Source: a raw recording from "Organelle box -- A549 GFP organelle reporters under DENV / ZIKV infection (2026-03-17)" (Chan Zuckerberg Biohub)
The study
Live A549 human lung adenocarcinoma cells, each well carrying one GFP-tagged organelle marker, were imaged in 3D every 6 h on a spinning-disk confocal in two uninfected wells, a Dengue-virus well and a Zika-virus well. The collection pairs organelle reporters with label-free phase under these conditions.

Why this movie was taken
It is one field of uninfected control well B3, one of 18 uninfected fields with this marker (wells A3 and B3). Left: GFP-tagged ACTB, a marker for the actin cytoskeleton, shown as the archive's maximum projection, which may not span the whole cell depth. Right: label-free phase, one plane, reconstructed from brightfield. There are only 5 frames, at 0, 6, 12, 18 and 24 h after the first; cells can move, divide or detach unseen between them. In infected wells, filming began a few hours after virus was added; no dose is given. Scale 0.353 µm per pixel. GFP is reduced in size and shown with gamma 0.7 and fixed contrast, so the brightest parts can saturate. Bleaching, drift and focus are not corrected. No channel reports infection, and the machine-predicted nucleus and membrane channels are not shown. Fields of one well may overlap and are not independent replicates. The field was not chosen for what it shows and may be uneventful.

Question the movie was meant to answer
Without virus, what do the ACTB signal, cell shape and cell number do over 24 h, as a baseline for the infected wells?

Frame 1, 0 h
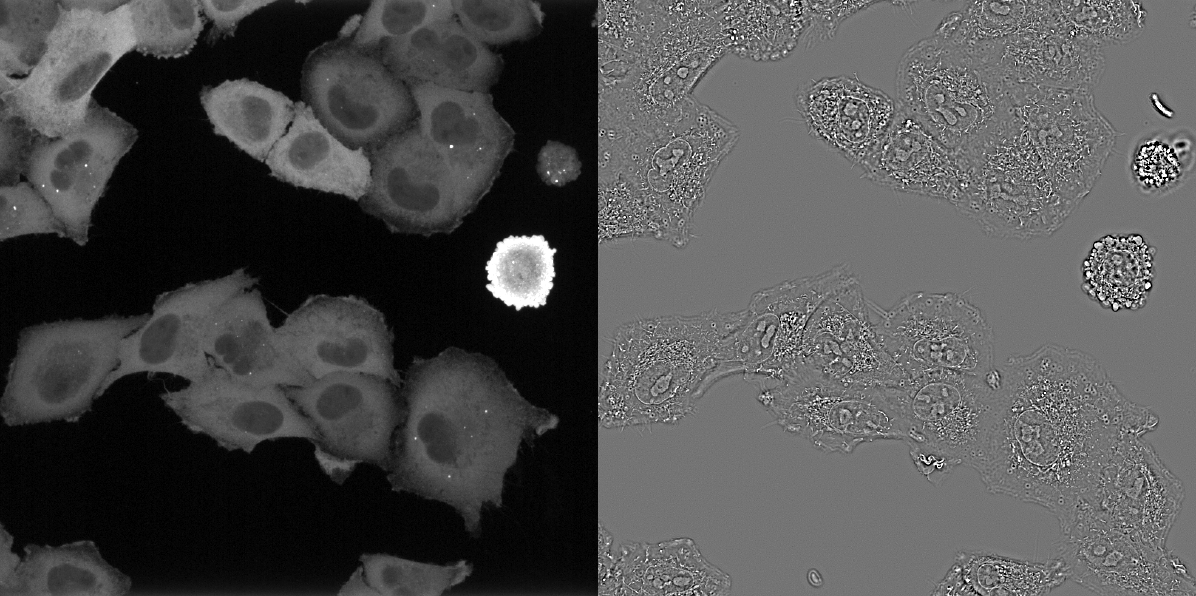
These are A549 lung carcinoma cells, epithelial cells that spread on the dish in loose islands. Their beta-actin (ACTB) cycles between soluble monomers and filaments: branched networks push out lamellipodia, bundles form filopodia and stress fibres, and a contractile cortex under the membrane sets cell shape. Flaviviruses can remodel the host cytoskeleton, so this uninfected well shows how much actin, shape and cell number change on their own.

At 0 h most cells are flat, in contact with neighbours and surrounded by open space to grow into. ACTB-GFP is mostly diffuse in the cytoplasm and low in nuclei, with few stress fibres, suggesting a large soluble pool, though projection can blur fine filaments. Free edges carry small ruffles and fine spikes, so actin is assembled there; the few bright cytoplasmic dots may be actin aggregates or endocytic structures. Expression varies between neighbours, and two or so spread cells beside the lower island appear in phase with almost no GFP, so the reporter misses some cells.

One isolated cell is round, covered in blebs and saturated in ACTB-GFP at its rim, fitting a contracted cortex and a thicker body. It may be in mitosis, loosely attached or dying; its broad, dimmer centre resembles an interphase nucleus, which argues somewhat against mitosis. A smaller, dimmer granular body nearby shows no nuclear shadow and may be a dead cell, though one frame cannot prove it.

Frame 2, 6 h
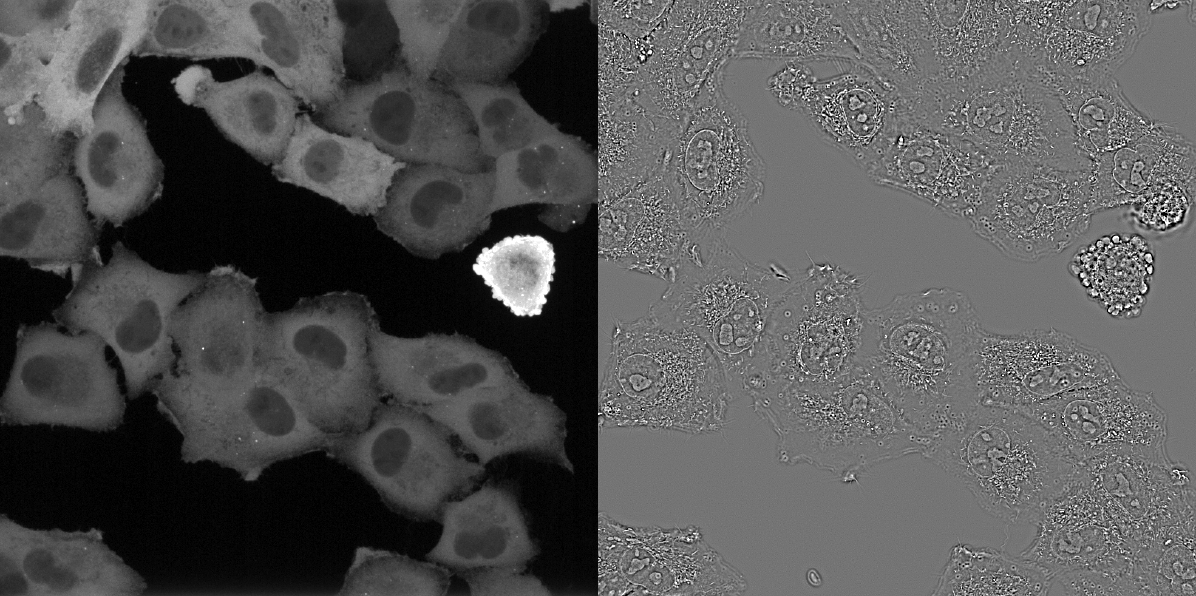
The cells are healthy enough to crawl and rearrange, and the islands are joining. Cells along the top now bridge the two upper islands, and a lower-island cell has reached toward the upper left group, with ACTB-rich ruffles on several free edges, which fits lamellipodial spreading. ACTB-GFP otherwise stays diffuse and low in nuclei, with no clear gain in stress fibres.

The lower island now shows about nine GFP-positive cells rather than seven. Two smaller neighbours lie where the single large cell was, so it may have divided unseen, but migration could also explain this. One bright upper cell has grown a rounded, ACTB-rich, blebby lobe, probably a contracting or ruffling protrusion.

The isolated round cell is still blebbing and partly saturated, with one dimmer, nucleus-like area. An ordinary mitosis, which usually lasts about an hour, is therefore unlikely; poor attachment or dying fit better. The granular body, now against the upper island, still carries ACTB-GFP and bright dots, at roughly half its earlier brightness where it can be seen clear of its neighbours. That would fit a dying cell losing contents, but also a change in thickness or overlap, so its state is uncertain.

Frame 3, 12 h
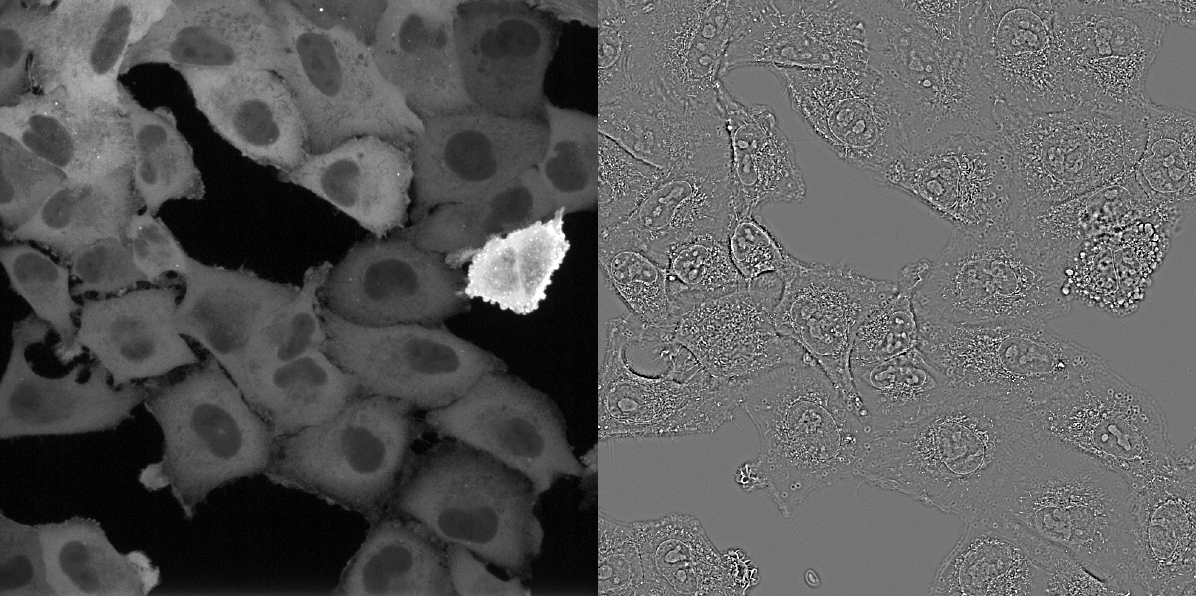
The islands are fusing into one sheet: crawling cells have closed the channel into a smaller gap. The dim upper-island cell with a kidney-shaped nucleus now touches the lower island, and cells bridge the left side too. GFP-positive nuclei rise from about 30 to 36. Several small cells on the left and two closely apposed nuclei in the lower island would fit recent division, but none was seen and cells may have entered the field.

The saturated cell gives the strongest hint of division. Where one nucleus-like area lay at 6 h, there are now two, separated by an ACTB-rich line that phase shows as a border too, which fits two daughters pressed together, with a binucleate cell the alternative. The pair is angular, with spiky extensions touching neighbours, and covers about 690 µm² against 480 at 6 h, so it is re-attaching although its rim still blebs. This argues against dying. The granular body is no longer distinct; it may have detached, re-spread or be hidden beside this pair.

The blebby lobe at 6 h was transient: its cell has flattened again. Similar ACTB-rich tufts now sit on other free edges, fitting local cycles of contraction and ruffling. Thread-like dark gaps in that cell's ACTB signal are probably mitochondria excluding a largely soluble pool; stress fibres remain scarce.

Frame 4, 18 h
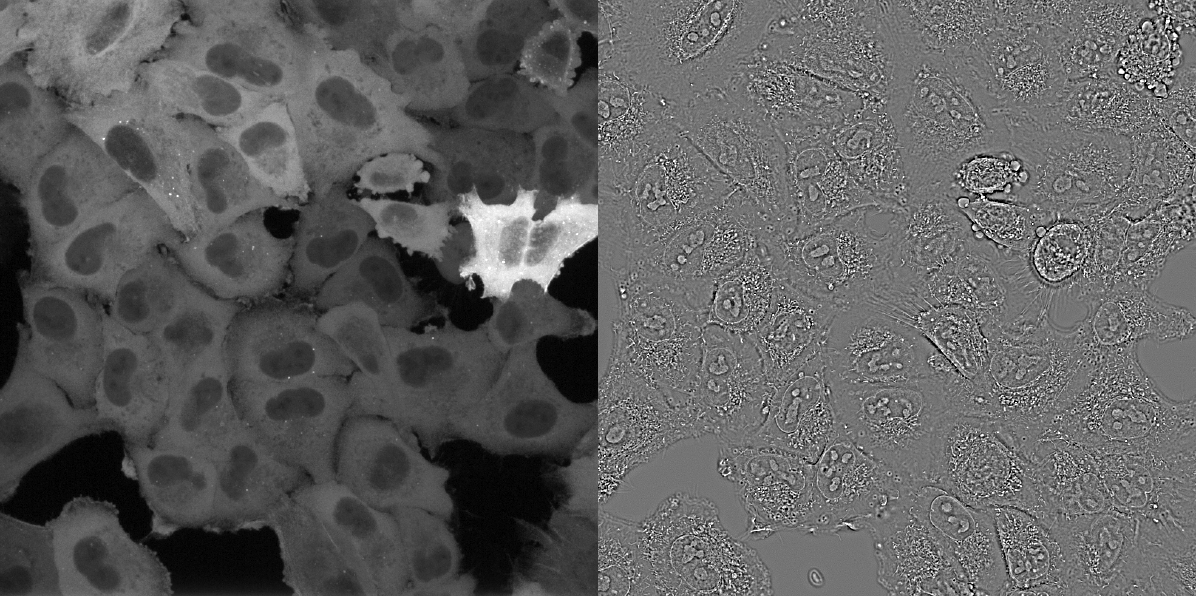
The sheet is nearly closed: crawling cells have reduced the central gap to a small hole, and flat cells meet along most borders. By phase, bare dish remains mainly along the lower left, bottom and right edges. The GFP-dark area at the lower right is not bare: phase shows at least two nuclei and granular cytoplasm there, so it holds cells without detectable reporter. GFP-positive nuclei rise from 36 to about 47. Untreated A549 cells elsewhere double in about 24 h [PMC7781920], which would give about 43, so division could supply most of this gain, with entry by crawling or chance adding the rest.

Two small, adjacent, blebbing cells with ACTB-rich edges look like daughters re-spreading after an unseen division. Beside them, a smooth, round, GFP-dim cell with radial fibres at its base fits mitotic rounding, the fibres being retraction fibres; in another uninfected field such a smooth sphere carries a metaphase-like plate. A granular, contracted, blebbing cell at the upper right still shows a nucleus, so it is probably not in mitosis; it may be re-spreading, loosely attached or dying.

The once-saturated pair has spread further, with concave, spiky edges and its two nuclei still side by side across the ACTB-rich line, so the dying reading is now unlikely. Elsewhere ACTB stays mostly diffuse; a few stress fibres stand out in a dimly labelled cell at the lower right.

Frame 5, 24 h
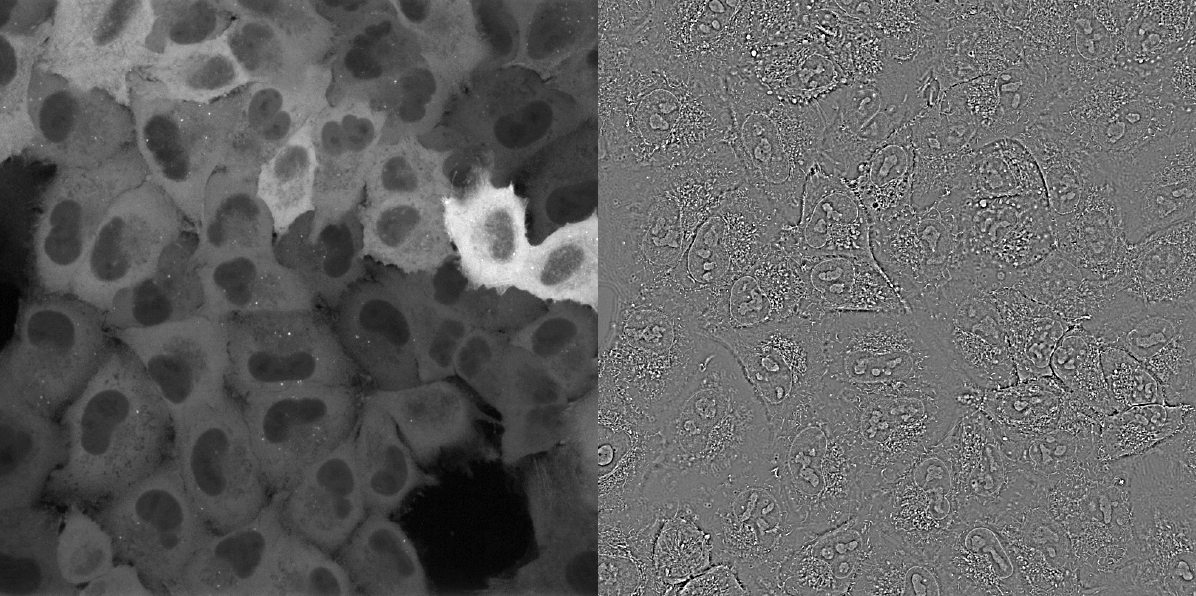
The sheet is now essentially continuous as cells spread into the last open space along the bottom and right; by phase almost no bare dish remains beyond a sliver at the left edge, and the GFP-dark area at the lower right is still occupied by cells without detectable reporter. GFP-positive nuclei rise from about 47 to 53. This gain is smaller than before, but such counts are too few to show that division or entry slowed. The total has roughly doubled in 24 h, about what division alone would give at the usual A549 rate, though entry and loss across the field's edges are not excluded.

The two blebbing cells have flattened side by side, supporting re-spreading daughters. The round cell is gone, and pairs of small, adjacent nuclei near its position could include its daughters, fitting completed mitosis. The once-saturated pair's nuclei have moved apart into two bodies joined by a broad bridge, favouring two daughters over one binucleate cell. The granular upper-right cell has left no obvious corpse.

The uninfected baseline is therefore growth, closing contacts and mostly diffuse ACTB of steady brightness, with stress fibres clear in only an occasional cell and transient rounding and blebbing.

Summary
A549 cells spread by assembling actin at free edges, while a contractile cortex controls rounding and blebbing. At 0 h they formed loose islands, with ACTB-GFP mostly diffuse in the cytoplasm, low in nuclei and raised in edge ruffles and spikes. By 6 h cells had reached between islands, and one had extended a rounded, ACTB-rich, blebby lobe that was gone by 12 h. At 12 h the islands were fusing; by 18 h only a small central hole remained, and by 24 h phase showed almost no bare dish.

Proliferation very probably contributed. The saturated, blebbing cell had one nucleus-like area at 0 and 6 h, two divided by an ACTB-rich line at 12 h, spread further by 18 h and became two bodies by 24 h. At 18 h a smooth round cell with radial fibres fitted mitosis, and two small blebbing neighbours had flattened by 24 h, like re-spreading daughters. No division was seen directly, and crawling in may also have added cells. Stress fibres stayed scarce. One granular body, possibly dead, was lost from view by 12 h.

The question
Partly answered. Without virus, ACTB-GFP stayed mostly diffuse with ruffled free edges and few stress fibres in all five frames, and median brightness over most labelled cell area changed by less than 6%. Cells remained mostly flat, changing from island cells with free edges (0 and 6 h) to packed sheet cells (18 and 24 h), with occasional rounding and blebbing. GFP-positive nuclei rose from about 26 to 30, 36, 47 and 53, marked by hand and including cut-off edge cells. This doubling matches the roughly 24 h doubling time of untreated A549 cells [PMC7781920], so division could account for it, but entry cannot be excluded and GFP-poor cells are missed. Rounding and blebbing are therefore not specific to infection, and three other uninfected fields show both. Cell death was not established here. One field cannot give rates, or show a viral effect without the infected wells.

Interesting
1. A blebbing cell recovered. The saturated cell looked dying or poorly attached, yet its area more than doubled in 24 h and it probably divided between 6 and 12 h, so blebbing alone is a poor death marker. Recovery is fairly certain, division likely. Mitotic cells in other uninfected fields are smooth spheres, so its blebbing probably was not mitotic rounding. Filming every 10 minutes with annexin V and a DNA dye would test this.

2. Stress fibres may be hidden. They are clearest in a dimly labelled cell at the lower right at 18 and 24 h, so a large soluble pool may mask them in brighter cells. In other work, actin-GFP marked stress fibres well in spread stem cells but added cytoplasmic haze in rounded ones [PMC4769141], and formins can reject some tagged actins, as shown in yeast [PMC10957077]; these A549 cells may also simply have few. My confidence is low to moderate; phalloidin staining of the same cells, compared with GFP level, would test this.

3. Many nuclei are kidney-shaped or lobed, already at 0 h and still at 24 h, so crowding alone is unlikely to explain them. Neighbouring organelles, lamin levels or earlier mitotic errors could. The shapes are clear, the cause a guess. Lamin and centrosome staining, plus DNA-labelled filming through mitosis, would distinguish these.

